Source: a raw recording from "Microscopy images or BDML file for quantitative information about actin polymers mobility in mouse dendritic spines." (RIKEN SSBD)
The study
The authors image cultured mouse hippocampal neurons before and after glutamate uncaging, a protocol for inducing structural long-term potentiation (sLTP) of spines, and ask how actin filaments affect the movement of large molecules inside spines.

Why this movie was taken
It is one short example from a collection covering several probes and conditions; the file name points to the structured illumination (SIM) part, Figure 4A. It shows a dendrite and spines of a neuron at 22 days in vitro (hippocampal by inference). Grey is EGFP, a soluble cell fill, so it shows shape, not actin or molecular movement. The archive also lists mCherry, but there is one channel. Single panel, 2D SIM, 0.016 µm per pixel as shown (enlarged 2x), field 9.5 µm wide. There are 13 unevenly timed frames. The archive lists only -11, +1, +5, +15 and +30 min from uncaging, so exact frame times are unknown. By inference, frames 1-3 precede uncaging and frame 4 is the first after, about +1 min. The target spine is unmarked and pulse settings are unknown. Black edge strips are probably drift-correction padding. Contrast is fixed (gamma 0.7); brightness normalisation between frames is unknown.

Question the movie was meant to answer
Does the fine shape of spines differ before and after glutamate uncaging, and if so, where and when?

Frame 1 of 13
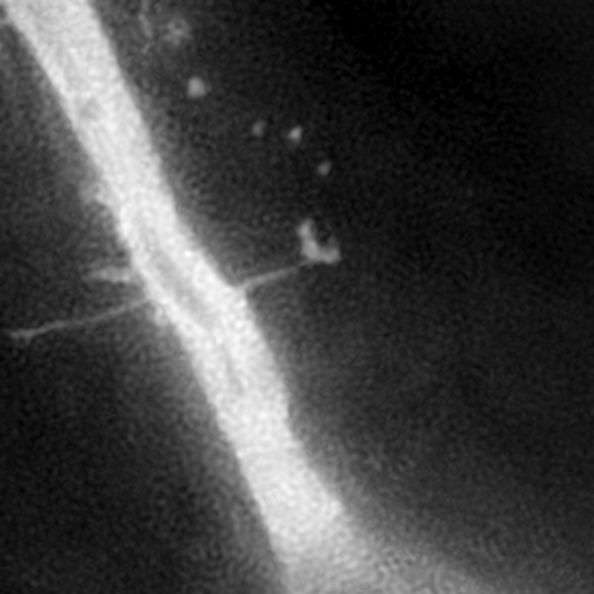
This hippocampal dendrite carries spines, the small compartments that receive most excitatory synapses. A spine's head houses the postsynaptic machinery, its narrow neck slows exchange with the shaft, and branched actin gives the head its shape. In other work, glutamate uncaging opens NMDA receptors at one spine, and the calcium entry activates CaMKII and Rho-family GTPases, which remodel actin so that the head swells within minutes and sometimes stays enlarged (PMC6123351). The experiment asks how that changes spine shape; EGFP reports only cytoplasm-filled outline, not actin or receptors.

The neuron is in its resting state, probably before uncaging. The shaft is about 1.3 µm thick, with elongated dim regions where organelles, probably mitochondria, exclude EGFP. The clearest spine has a neck about 1 µm long, so thin that its width is near the resolution limit, and a head that is a cupped, two-lobed structure about 0.7 µm across rather than a ball. Such concave heads may curve around a presynaptic bouton, which is unlabelled here. Opposite, the dendrite extends a filopodium-like process about 2 µm long with barely any head, beside a shorter protrusion. The isolated puncta may be spine heads or pieces of another process whose connections lie out of focus. The cupped spine is a plausible target, but nothing yet confirms it.

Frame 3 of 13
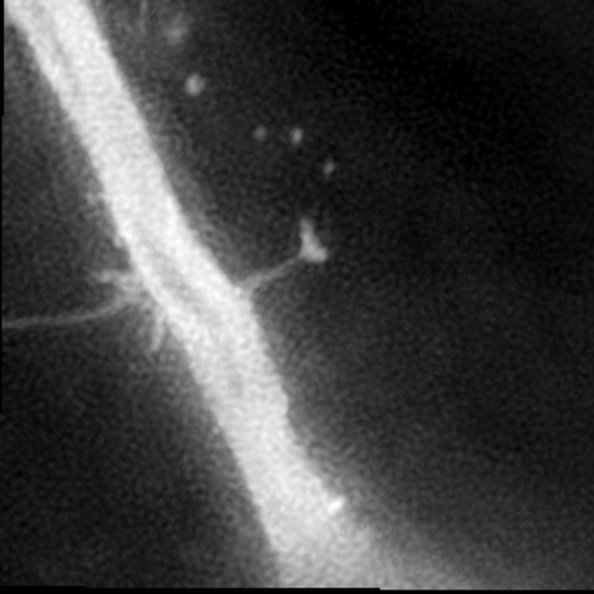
Before uncaging, by the inferred timing, the dendrite is already reshaping its protrusions, as expected if their actin turns over continuously. The cupped spine folds in or withdraws its outer lobe: the head narrows from about 0.7 to 0.4 µm across, and the open cup becomes a compact wedge, mostly by frame 2. Its total EGFP signal stays within a few percent and its area falls by only about 15%, so the spine has probably rearranged its cytoplasm rather than lost head volume. The neck stays thin.

Across the shaft, the filopodium swings and bends, and its tip now runs past the field edge, so its length can no longer be measured. Beside its base, the dendrite shows a short spike, about 0.5 µm long, and the neighbouring stub changes outline. In other work, such filopodia probe for axonal partners, with actin assembly at the tip balanced by myosin-II-driven retrograde flow (PMC9998662).

This restlessness sets the baseline: a response to glutamate must be larger, or more sustained, than these spontaneous changes.

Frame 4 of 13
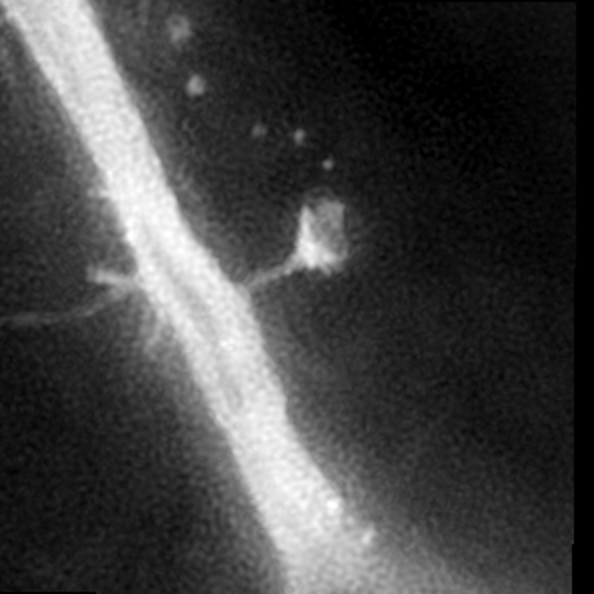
The spine with the thin neck abruptly enlarges its head, making it the likely uncaging target. The head widens from about 0.4 to 0.8 µm and lengthens from about 0.7 to 1.2 µm, covering at least three times its former area, and its total EGFP signal rises four- to fivefold. That far exceeds the earlier restlessness, when both stayed within about 10%, and no other protrusion grows comparably.

The head does not inflate as a ball. It spreads a dim, thin veil from a bright base and side ridge, with small points along its lower edge. Probably calcium entry through NMDA receptors has activated CaMKII and Rac/Cdc42, and Arp2/3-branched actin is pushing the membrane out like a small lamellipodium; EGFP cannot show this. The veil makes up more than half of the new area, but the base and ridge hold most of the signal and brighten relative to the shaft, so the spine has probably taken in cytoplasm and thickened there too. The isolated puncta keep their brightness and sharpness, so general refocusing cannot explain this. The neck stays thin and about 1 µm long, which would help confine signalling to this spine.

Across the shaft, the stub sharpens while the spike fades, within their usual fluctuation. Whether the enlargement lasts remains open.

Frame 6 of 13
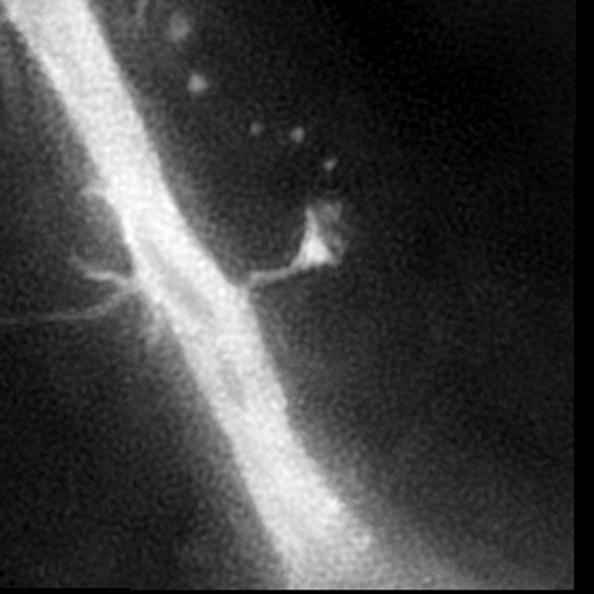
The stimulated spine keeps its enlarged reach but is already remodelling the new head. The thin veil first holds and spreads slightly, with a second point at its far edge. By now it has dimmed and broken into patches, while the cytoplasm forms a compact bright wedge with a spur along one side. The faint outer limit is still about 0.8 by 1 µm, yet the head's area has slipped to about 2.5 times, and its EGFP signal to about three times, the level before uncaging. Probably the initial burst of branched actin is giving way to local disassembly and retraction. The wedge is no brighter than the first base and covers less area, so nothing shows a thickening core; the veil is simply going first. In other work, a stimulated spine's large early volume gain likewise falls over several minutes toward a smaller, sustained one (PMC6123351). The sheet could also have tilted out of focus, so lost volume is not proven.

The neck stays about 1 µm long, but its base broadens and its course straightens, perhaps as actin or cytoplasm redistributes there.

Across the shaft, the stub thins and extends from about 0.7 to 1 µm with a bent tip, and a small nub farther along the shaft becomes clearer. Such motility resembles the baseline, so it need not reflect spread of the stimulus.

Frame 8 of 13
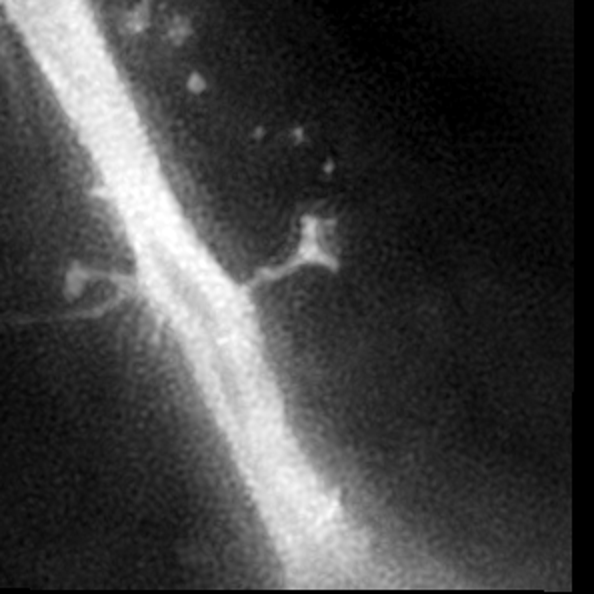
The stimulated spine loses much of its sheet-like expansion and opens into a forked head that recalls the cupped shape before uncaging but is still clearly larger. First the upper spur curls over a dim hollow while the wedge stays bright; then the wedge thins into two narrow arms with a faint side lobe. The arms still span about 0.7 by 0.9 µm. Head area is about twice, and its EGFP signal about two and a half times, the level before uncaging, so part of the gain remains as well as the reach. Probably filament disassembly now outpaces branched assembly, and cytoplasm drains back through the neck, though a head tilted out of the plane would also look emptier. The neck remains about 1 µm long, with a small swelling near its base.

Across the shaft, the stub hooks its tip, then fills it into a head roughly 0.3 by 0.5 µm, making it look spine-like. That exceeds its earlier fluctuations, but spontaneous maturation and spread of the stimulus cannot be separated here. The neighbouring filopodium stays thin and headless.

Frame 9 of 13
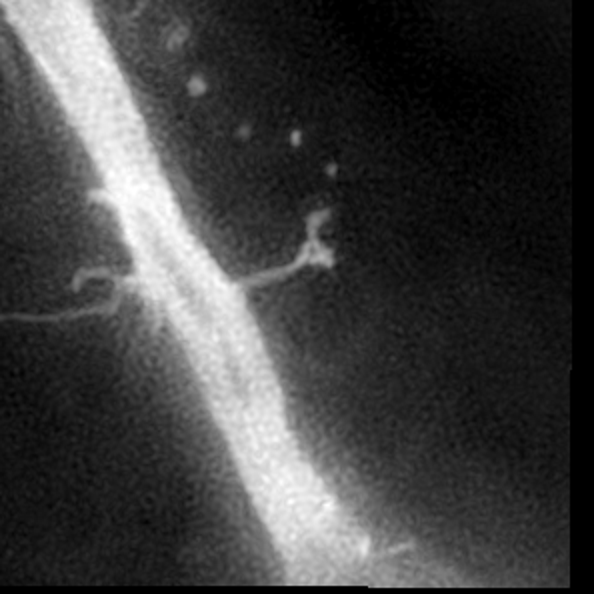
The stimulated spine gives up the last of its sheet and gathers its cytoplasm into two unequal lobes, so the post-uncaging head is still being remodelled. Its EGFP signal drops by more than a third in this one step, while its area settles at about 1.4 to 1.5 times the level before uncaging. The far arm thins and hooks outward at its tip, while the near arm gathers into a small filled patch beside a dim gap where the neck divides. The head still spans about 0.9 by 0.5 µm, longer than just before uncaging but far emptier than the first sheet. Actin is probably assembling and dismantling locally within each lobe, perhaps around an unlabelled bouton. The neck's swelling is gone, leaving a smooth neck just over 1 µm long, so that bulge was transient.

Across the shaft, the stub loses its filled head and becomes a thin, back-curved hook, which weakens my suggestion that it was maturing into a spine. The nub farther along also hooks, and a thin process about 0.6 µm long appears near the dendrite's lower end. The small isolated puncta stay sharp, so a general focus shift is an unlikely cause, but each process could still tilt through the plane; none shows spread of the stimulus.

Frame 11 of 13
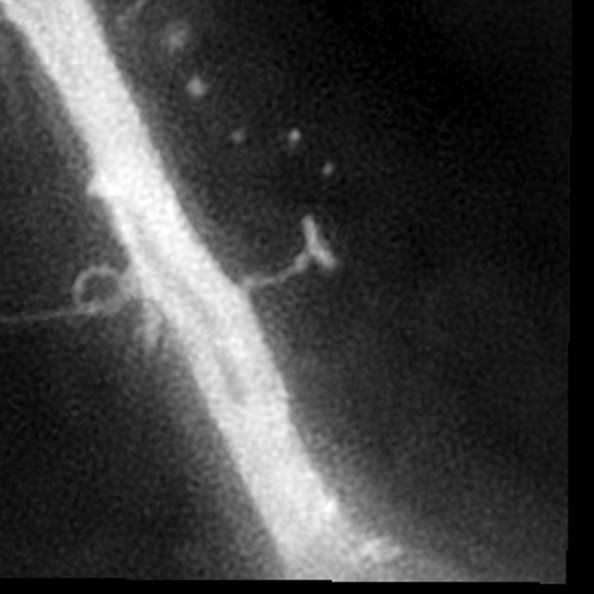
The stimulated spine slims its head further, though it has not quite returned to its size before uncaging. The far arm first loses its outward hook and straightens while the near lobe stays broad; then that lobe narrows and the dim gap at the fork closes. What remains is a bar about 0.9 µm long and 0.2 µm wide set across the neck tip, perhaps a thin cup seen edge-on. Its area and EGFP signal are still roughly a third above the earlier baseline, so a small part of the gain persists along with the reach. Actin disassembly and membrane retraction probably trim the lobes, though a tilted head would look similar. The neck, still about 1 µm long, becomes thinner, dimmer and wavy in its middle, which argues against lasting neck widening here.

Across the shaft, the hooked stub curls further into a ring about 0.7 µm across whose tip meets or overlaps the filopodium; contact cannot be proven in one plane. Short spikes beside it become clearer, while the nub shortens to a blunt bump. The thin process near the lower end lengthens, then shortens or folds into a stubby patch close to the shaft. These protrusions remain restless, with no shared growth that would suggest spread of the stimulus.

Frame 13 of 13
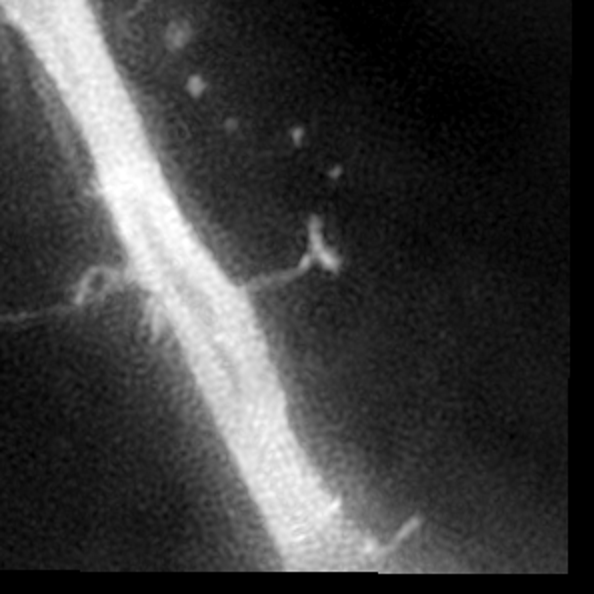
The stimulated spine briefly rebuilds a broader head, then slims it again, so its actin remains dynamic around a size somewhat above the starting one. In frame 12 the far tip flares and the near lobe fills and splays, widening the head to about 0.7 µm; by now it is a narrow fork nearly 1 µm long. Probably a burst of branched assembly was followed by disassembly, although rotation of a thin cup through the focal plane could look similar. The flare adds only about a quarter to the head's area and signal, far less than the jump at uncaging, so it gauges late fluctuation rather than matching the glutamate response. The neck straightens but stays thin and about 1.1 µm long.

Across the shaft, the curled stub tightens into a smaller loop, and the filopodium's inner stretch fades, so contact is still unproven. The nub breaks into faint points, while the process near the lower end extends again, already thin in frame 12 and now about 0.8 µm long.

Overall, the spine enlarged sharply at the inferred stimulation time and then lost most of that gain. It keeps a modest remainder, about 1.3 to 1.5 times its earlier area and EGFP signal, while the larger isolated punctum near the shaft stays within about 5% of its starting brightness. That fits a large transient followed by a smaller plateau, as reported in other cultured neurons (PMC6427002), but one plane cannot establish volume.

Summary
A spine's actin network sets its head shape, while its narrow neck restricts exchange with the dendrite. In other work, glutamate drives NMDA-receptor calcium entry, and CaMKII and Rho-family GTPases then remodel actin and enlarge the head (PMC6123351). EGFP shows only the resulting outline.

In frames 1-3, inferred to precede uncaging, one thin-necked spine folds its cupped head into a wedge about 0.4 µm wide, with almost no change in EGFP signal. In frame 4, about +1 min by inference, its head abruptly spreads into a thin sheet about 0.8 by 1.2 µm with a bright base, probably pushed out by branched actin. The sheet persists through frame 5, breaks up in frame 6 and becomes an open fork by frame 8, still about twice the earlier area. The head then remodels as lobes (frame 9), a narrow bar (11), a brief flare (12) and a slim fork nearly 1 µm long (13), staying modestly larger than before. Its neck stays thin and about 1 µm long. Across the shaft, filopodia and a stub remodel throughout. Exact times after frame 4 are unknown.

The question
The movie answers it partly. Fine shape does differ before and after the inferred uncaging: the thin-necked spine, and no other visible protrusion to a comparable degree, roughly triples its head area and raises its EGFP signal four- to fivefold between frames 3 and 4. The change is in the head, with little lasting change in the neck. Most of it is transient: by frame 8 the area is about twice, and from frame 9 about 1.2 to 1.8 times, its earlier level, ending near 1.3 to 1.5. The baseline varied by only about 10%, and small isolated puncta stay sharp throughout, so a general focus shift does not explain the remainder. A large transient followed by a smaller plateau fits structural potentiation described in other work (PMC6427002, PMC6123351), but this is suggestive, not proof. The target and timing are inferred, this is one spine without an unstimulated control, and a head tilting in one optical plane could mimic gained or lost area.

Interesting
1. The spine expands as a thin sheet joined to a bright base and ridge (frame 4), rather than as a ball. The sheet, more than half of the area, may use a lamellipodium-like actin edge. Yet total EGFP rises at least as much as area, and mostly in the base and ridge, so the spine probably thickens there while it spreads. Confidence is moderate for the shape and low for the mechanism. Volumetric super-resolution with labelled actin, with and without Arp2/3 inhibition, would test it.

2. The dendrite keeps an elongated EGFP-excluding region in the shaft near the spine's base from frame 1 to 13. It is probably an anchored mitochondrion, which could supply energy for remodelling; in other work, dendritic mitochondria stay in place for an hour or more and support spine plasticity nearby (PMC10766606). Confidence is high that the region persists, moderate on its identity and low on its role here. A mitochondrial marker, then local mitochondrial depletion before uncaging, would test this.

3. The dendrite puts out a thin process near its lower end in frame 9, lengthens it in frame 10, shows only a stubby patch in frame 11 and extends a thin process again in frames 12 and 13. A local actin-nucleating hotspot could explain this, but so could one process folding or moving through focus. Confidence is low. Fast z-stacks with actin and nucleator markers would separate these, and unstimulated controls would test dependence on glutamate.

